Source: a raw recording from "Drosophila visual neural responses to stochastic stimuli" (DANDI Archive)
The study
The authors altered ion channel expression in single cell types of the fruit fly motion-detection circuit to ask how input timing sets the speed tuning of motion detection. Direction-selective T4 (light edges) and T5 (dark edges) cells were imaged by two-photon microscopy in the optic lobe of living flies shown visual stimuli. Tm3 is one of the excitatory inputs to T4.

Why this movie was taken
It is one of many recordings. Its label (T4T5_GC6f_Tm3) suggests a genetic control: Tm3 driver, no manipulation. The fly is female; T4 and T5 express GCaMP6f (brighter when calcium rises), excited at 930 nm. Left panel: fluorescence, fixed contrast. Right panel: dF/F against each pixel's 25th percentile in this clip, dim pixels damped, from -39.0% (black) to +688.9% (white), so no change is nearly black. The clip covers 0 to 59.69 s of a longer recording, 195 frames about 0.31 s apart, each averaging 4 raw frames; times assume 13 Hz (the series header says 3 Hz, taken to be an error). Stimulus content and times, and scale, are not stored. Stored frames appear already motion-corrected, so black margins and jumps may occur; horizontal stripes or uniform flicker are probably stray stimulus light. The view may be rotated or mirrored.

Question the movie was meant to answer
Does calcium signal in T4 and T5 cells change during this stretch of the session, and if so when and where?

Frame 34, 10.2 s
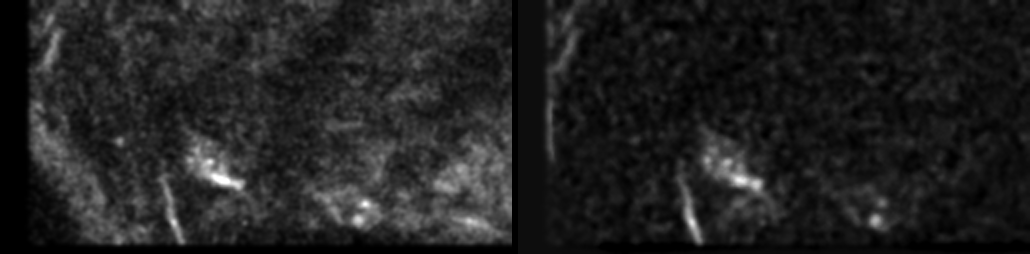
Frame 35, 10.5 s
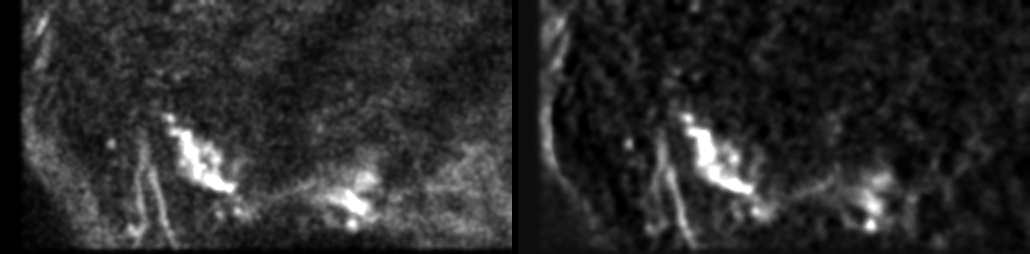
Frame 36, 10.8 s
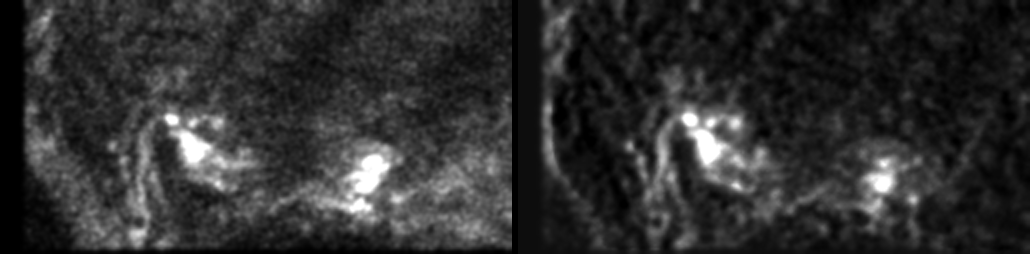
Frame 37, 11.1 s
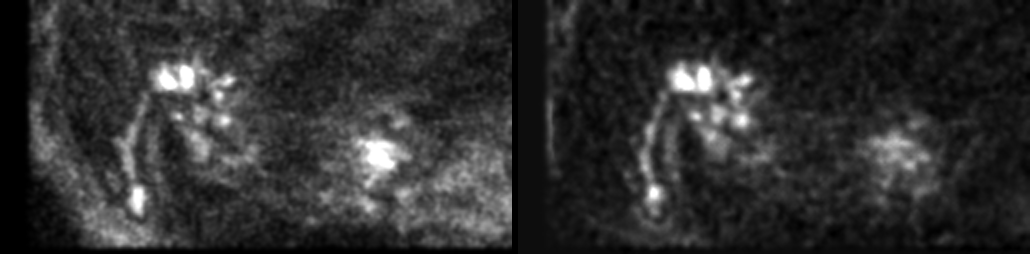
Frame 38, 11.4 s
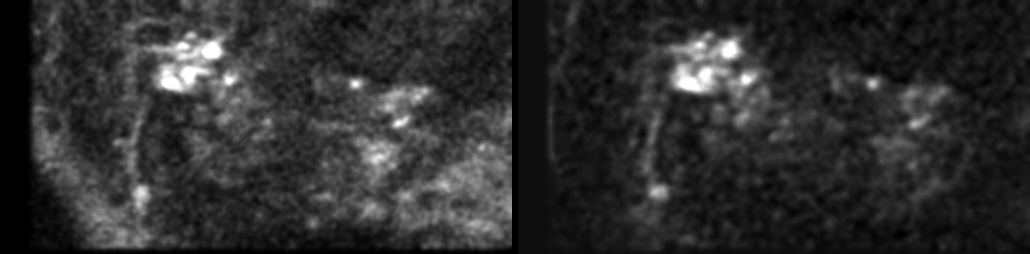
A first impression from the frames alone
Outward sweeps use an outer pair of bands and the inward sweep an inner pair, as expected if an oblique edge reverses across four lobula plate layers. Seen: at 10.5-12.3 and 22.8 s T4/T5 activity sits in two widely separated bands and moves outward. At 35.4-35.7 s two closer groups lie mostly between them while activity moves inward. Together these suggest four parallel bands, not two. Known: the four layers each prefer one cardinal direction, and opposite directions occupy neighbouring layers (1/2 and 3/4). Inference: motion oblique to the fly's cardinal axes would drive layers 1 and 4 together, and its reversal layers 2 and 3. That single account explains the paired patches, their spacing and the switch at reversal, so it competes with linked compartments of the same cells. At 28-31 s one inner-looking and one outer-looking site are active, perhaps a third combination. Tissue slip before 34.5 s makes exact positions less certain.

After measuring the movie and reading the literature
Reversed motion swaps outer for inner brain layers
In one fly, one strong reversed sweep of activity lit an inner pair of nerve-fibre bands where two earlier sweeps had lit an outer pair, which fits the known one-direction-per-layer map, but the nested pattern was clear in only one of six flies.

T4 and T5 terminals fill four layers of the lobula plate, each with its own preferred direction, and opposite directions lie in neighbouring layers (established; PMC8769539). The first reader proposed that outward sweeps here use the outer pair of layers and an inward sweep the inner pair.

What speaks against it comes first. The stimulus log and layer markers needed to test the cause are not stored. The nested pattern is clear in only one of six movies. Within this fly, the inner pair rests on one of two inward sweeps: the second, at 46-48.5 s, is weak and does not favour the inner bands. In the upper half of the field the right-hand bands overlap.

Within those limits the swap is real. In the lower half, both full outward sweeps, and a partial one at 58.5 s, peak at x near 102-112 and 186-190. The strong inward sweep at 34.8-36.3 s peaks at 133 and 167, with a dip at 143 that is also dim at rest. Four fixed bands read 80/42/33/99 in the first outward sweep and 29/64/99/25 in the inward one. The left site shifts right and the right site shifts left in 6 of 6 stripes each. Single stored frames and a local baseline show the same, so maximum projection and the dF/F baseline did not make it; four-frame averaging blurs the sweep but cannot create separate bands (inference). Slip was at most 5 px and no sideways shift aligns the maps.

All five sister movies share the timetable, two sweeps one way and two back. The left-side offset on reversal is clear in two of them (other2, other3), weak in other5 and absent in other4; other6 shows one pair that cannot be assigned. In other2 the right side shifts the opposite way from the main movie.

The best account is that reversal moves activity between opponent layers. Whether the motion was oblique, and whether that came from the screen, the head or position-dependent tuning, is untested; the variation between flies argues against a common diagonal stimulus as the whole story.

This is ordinary physiology. Joint layer activation by diagonal motion is published (PMC5047565), and diagonal tuning that varies across the lobula plate is too (PMC8769539). What remains is one unlabelled example. The source paper could not be opened. The stimulus log and the remaining frames of this recording would decide.

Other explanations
(1) Motion along one cardinal axis, with the second opponent pair recruited by broad or position-dependent tuning, head angle or eye curvature: about 0.45, overlapping the main account. For: left-side offsets in other2 and other3 with variable right sides; diagonal, position-dependent tuning in PMC8769539. Against: outer bands about equally strong in the main movie (80 and 99). Needs the stimulus log.
(2) Linked compartments of the same cells (dendrites and terminals): about 0.08. For: paired patches move together. Against: both sites change on reversal (6 of 6 stripes each side), inside what looks like one neuropil. No compartment marker.
(3) Tissue slip or focal change: about 0.05. For: up to 5 px slip, and reduced upper-left fibre correlation in outward frames (0.57-0.74). Against: no rigid shift matches, soma texture stable, the two sides move in opposite directions.
(4) Light versus dark edges (T4 versus T5) rather than direction: about 0.05. Against: E1 and E2, probably of two polarities, share bands (r = 0.65) and the sweep itself reverses. Polarity is not stored.

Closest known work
Nearest: PMC5047565 (passages read): two-photon GCaMP5 in T4/T5 terminals; cardinal gratings activate specific sublayers, and 45-degree diagonals activate regions overlapping those of both component directions. Same: terminals, layers, joint activation by diagonal motion. Different: known grating directions, not moving sweeps that swap pairs. What is left as new: only an unlabelled example of the swap in one fly.
PMC8769539 (passages read): ON and OFF edges in eight directions, GCaMP6f; layers A and B contain diagonally tuned subgroups that vary with dorsoventral position, and opposite-tuned layers are adjacent. Same: layer-resolved edge responses. Different: population tuning, not paired sweeps.
PMC5582866 (abstract only): four subtypes tuned to the cardinal directions.
PMC6823504 (opened, no keyword match): not used.

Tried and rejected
Rigid-shift matching (no match). The 28-31 s activity as a third sweep combination (slow, nearly stationary). A single pairing rule for all flies: rejected by other2, other3 and other4. Whole-map correlation as proof of switching in every fly: E1-E3 is 0.56 in other4 and 0.62 in other5, higher than the same-direction E1-E2 (0.34 and 0.24), so it fails there. E4 as a second example of the inner pair: not supported. My earlier claim of left-pair order in at least three sisters is narrowed to two clear and one weak. Windows in a check were chosen after seeing the maps, and neighbouring stripes are not independent, so the stripe counts are descriptive.

